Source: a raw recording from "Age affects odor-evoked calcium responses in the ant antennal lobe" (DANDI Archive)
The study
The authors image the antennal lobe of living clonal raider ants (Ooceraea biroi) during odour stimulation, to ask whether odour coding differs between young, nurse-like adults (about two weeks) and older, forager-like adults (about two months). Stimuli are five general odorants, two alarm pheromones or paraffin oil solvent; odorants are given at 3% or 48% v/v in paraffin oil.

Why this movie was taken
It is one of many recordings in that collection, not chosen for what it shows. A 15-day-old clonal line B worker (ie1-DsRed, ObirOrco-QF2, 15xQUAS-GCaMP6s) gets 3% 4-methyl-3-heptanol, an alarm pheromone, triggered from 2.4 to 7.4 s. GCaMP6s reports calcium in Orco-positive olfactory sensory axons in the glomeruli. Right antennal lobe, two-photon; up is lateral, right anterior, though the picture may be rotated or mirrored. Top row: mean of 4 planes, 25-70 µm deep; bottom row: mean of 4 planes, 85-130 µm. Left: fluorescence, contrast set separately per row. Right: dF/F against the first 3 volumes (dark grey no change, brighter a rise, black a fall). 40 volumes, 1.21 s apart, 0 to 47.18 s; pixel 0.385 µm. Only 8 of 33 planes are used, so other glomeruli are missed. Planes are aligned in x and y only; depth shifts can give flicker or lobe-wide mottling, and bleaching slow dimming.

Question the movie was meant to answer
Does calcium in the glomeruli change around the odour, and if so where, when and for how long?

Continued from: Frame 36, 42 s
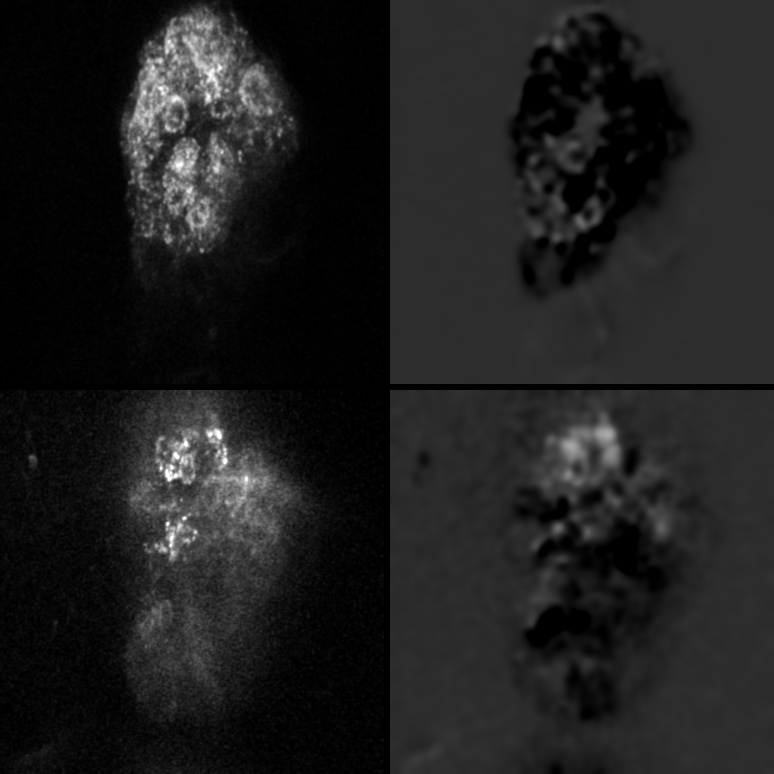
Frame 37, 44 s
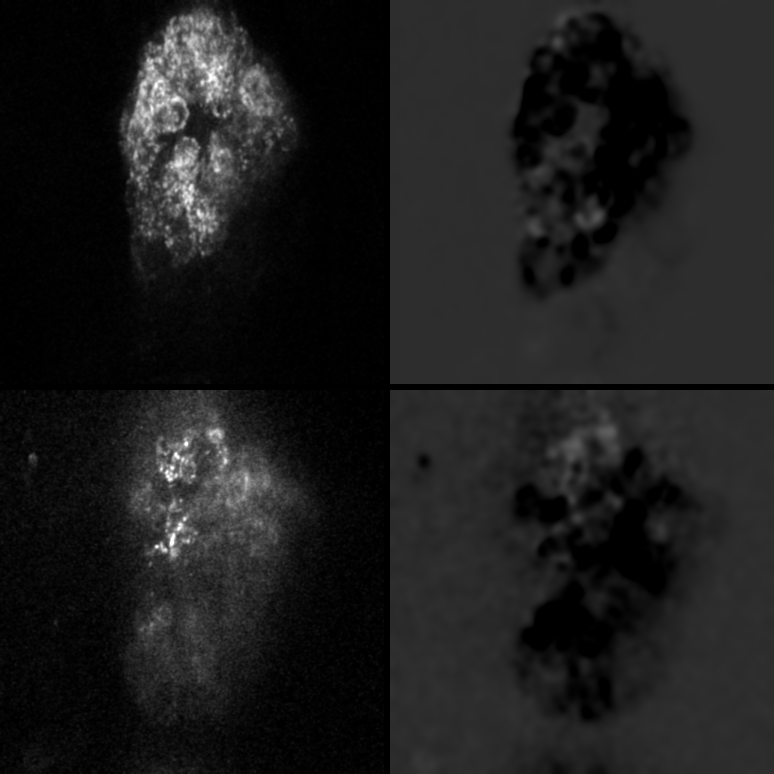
Axons across the deep lobe dim together within one volume, 36 s after the odour trigger ended. This departs from the end-to-end alternation I described at 42 s: the lateral cluster loses much of its rise while the anterior strands also fade, so motion between just two positions is too simple. Falling calcium could explain part of the lateral decline, but those terminals also change arrangement, and their anterior group softens from bright beads into a smoother outline.

Decay from earlier firing cannot carry the other axons below baseline. The loss along the posterior and lateral edge of the large medial glomerulus roughly doubles, and the anterior loss expands. Beaded axons just medial to the lateral cluster stay bright and look more compact, which argues against bleaching alone. Superficially, the medial-end ring dissolves into coarse streaks as the dim core opens and a neighbouring glomerulus shows a wider ring. A depth shift fits all this better than synchronized inhibition, and nothing suggests a pheromone response.

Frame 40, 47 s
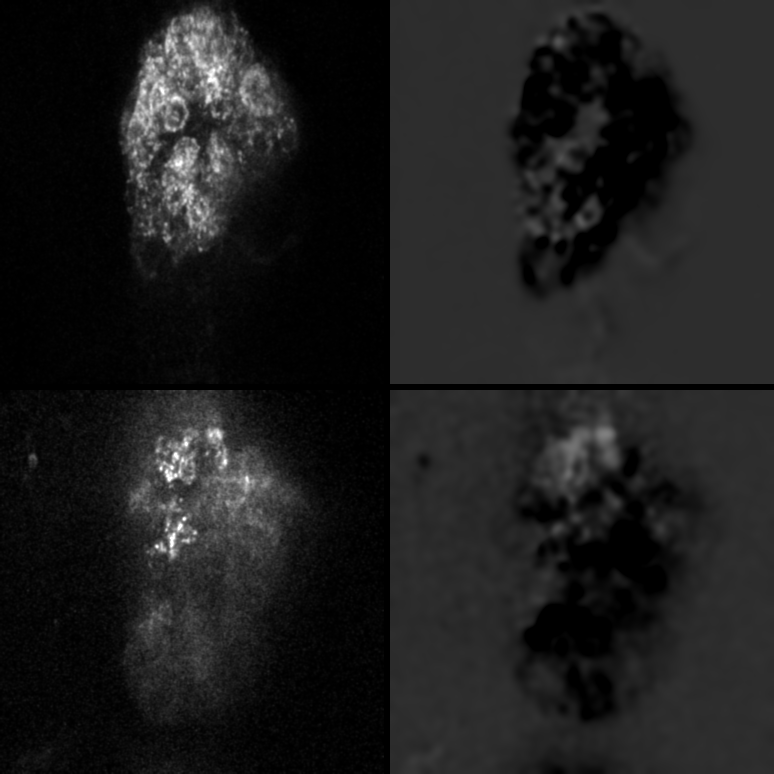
The lobe ends the recording with no pheromone-linked calcium visible, about 40 s after the odour trigger ended; the medial axons that brightened at 7 s are now far below baseline with the neuropil around them. The lateral cluster rebounds from its 44 s dip, rising at 45 s, peaking at 46 s and partly fading at 47 s. A spontaneous calcium burst could do this, but its anterior group regains the beads lost at 44 s, as if the same axons had re-entered the planes. The losses in the anterior deep neuropil and the large medial glomerulus ease slightly at 45 s, expand at 46 s as the lateral cluster peaks, then partly ease again at 47 s. Opposite changes in the same volume favour a depth shift, perhaps with spontaneous lateral calcium on top.

Superficially, much of the lobe stays below baseline while a medial ring persists, and a fine fibre outside the lobe changes its course, so tissue is still moving. Average superficial fluorescence is about 25% lower than at the start, a steady loss that bleaching could explain in part. Responses in unsampled glomeruli, or ones too weak to exceed this motion, remain possible.

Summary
Orco-positive sensory axons carry odour signals from the antenna into glomeruli, where calcium entry drives transmitter release onto projection neurons and local interneurons. GCaMP6s reports only the axons' side of this circuit.

During the 2.4–7.4 s pheromone trigger, one site brightened in a way that is probably evoked: axons at the anterior edge of the large medial glomerulus. They rose between 6 and 7 s and stayed about 20–45% above baseline until 22 s, apart from a jump to 66% at 19 s that accompanied a tissue shift. They neared baseline by 25 s.

Axon strands anterior to the lateral cluster brightened from 11 s, peaked near 40% at 19 s and returned to baseline by about 30 s. Other changes look like motion. The lateral cluster stayed mostly above baseline from 31 s, while terminals at the posterior edge of the medial glomerulus and a strip at the anterior margin repeatedly appeared together and vanished within a volume or two. Changing outlines and paired gains and losses suggest tissue moving through the planes. Superficial fluorescence also fell steadily, by about 25%, from drift and perhaps bleaching.

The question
Probably yes, at one medial site, from 7 s, 4–5 s after the trigger, for about 15 s. In this recording alone, motion could mimic it: the lateral cluster already swings by about 15% without odour. Recurrence makes the case stronger. A second recording of this ant with 3% 4-methyl-3-heptanol shows a rise at the matching place from 7 s, and two other young ants do so at a similar place from 7 s; this ant's propionic acid recording does not. The strands are a less certain second site: they rise in both pheromone recordings of this ant, but also briefly with propionic acid. The late lateral rise occurs with propionic acid too, so it is unlikely to be pheromone-specific. Exact size and duration stay uncertain because of motion and dimming, no solvent-only recording was compared, and unsampled glomeruli may also respond.

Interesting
1. The lateral cluster stays mostly bright from 31 s, while neighbouring neuropil falls. Late spontaneous firing is possible on top of drift; my confidence is low. All 33 planes, three-dimensional alignment and a calcium-insensitive marker in the same axons would separate them, and odour-free trials would show whether it recurs.

2. Several superficial glomeruli show bright rims around dimmer centres, especially at 36 and 47 s. Sensory terminals may occupy the outer shell, leaving the centre to other neurites; in honeybees, traced sensory axons branch mainly in the outer regions of glomeruli (PMC4148592). The rims are clear, but the arrangement here is only moderately certain. Co-labelling sensory axons and projection neurons, with synaptic markers, would test it.

3. The medial pheromone candidate outlasts the trigger by about 15 s, and by longer in this ant's second recording. Purified GCaMP6s loses half its signal in about 0.8 s at 20 °C (PMC5138832), so sensor decay alone is unlikely to explain this. Lingering odour or prolonged firing could; I am unsure which. Measuring odour at the antenna and recording from its sensilla during the same pulse would distinguish them.

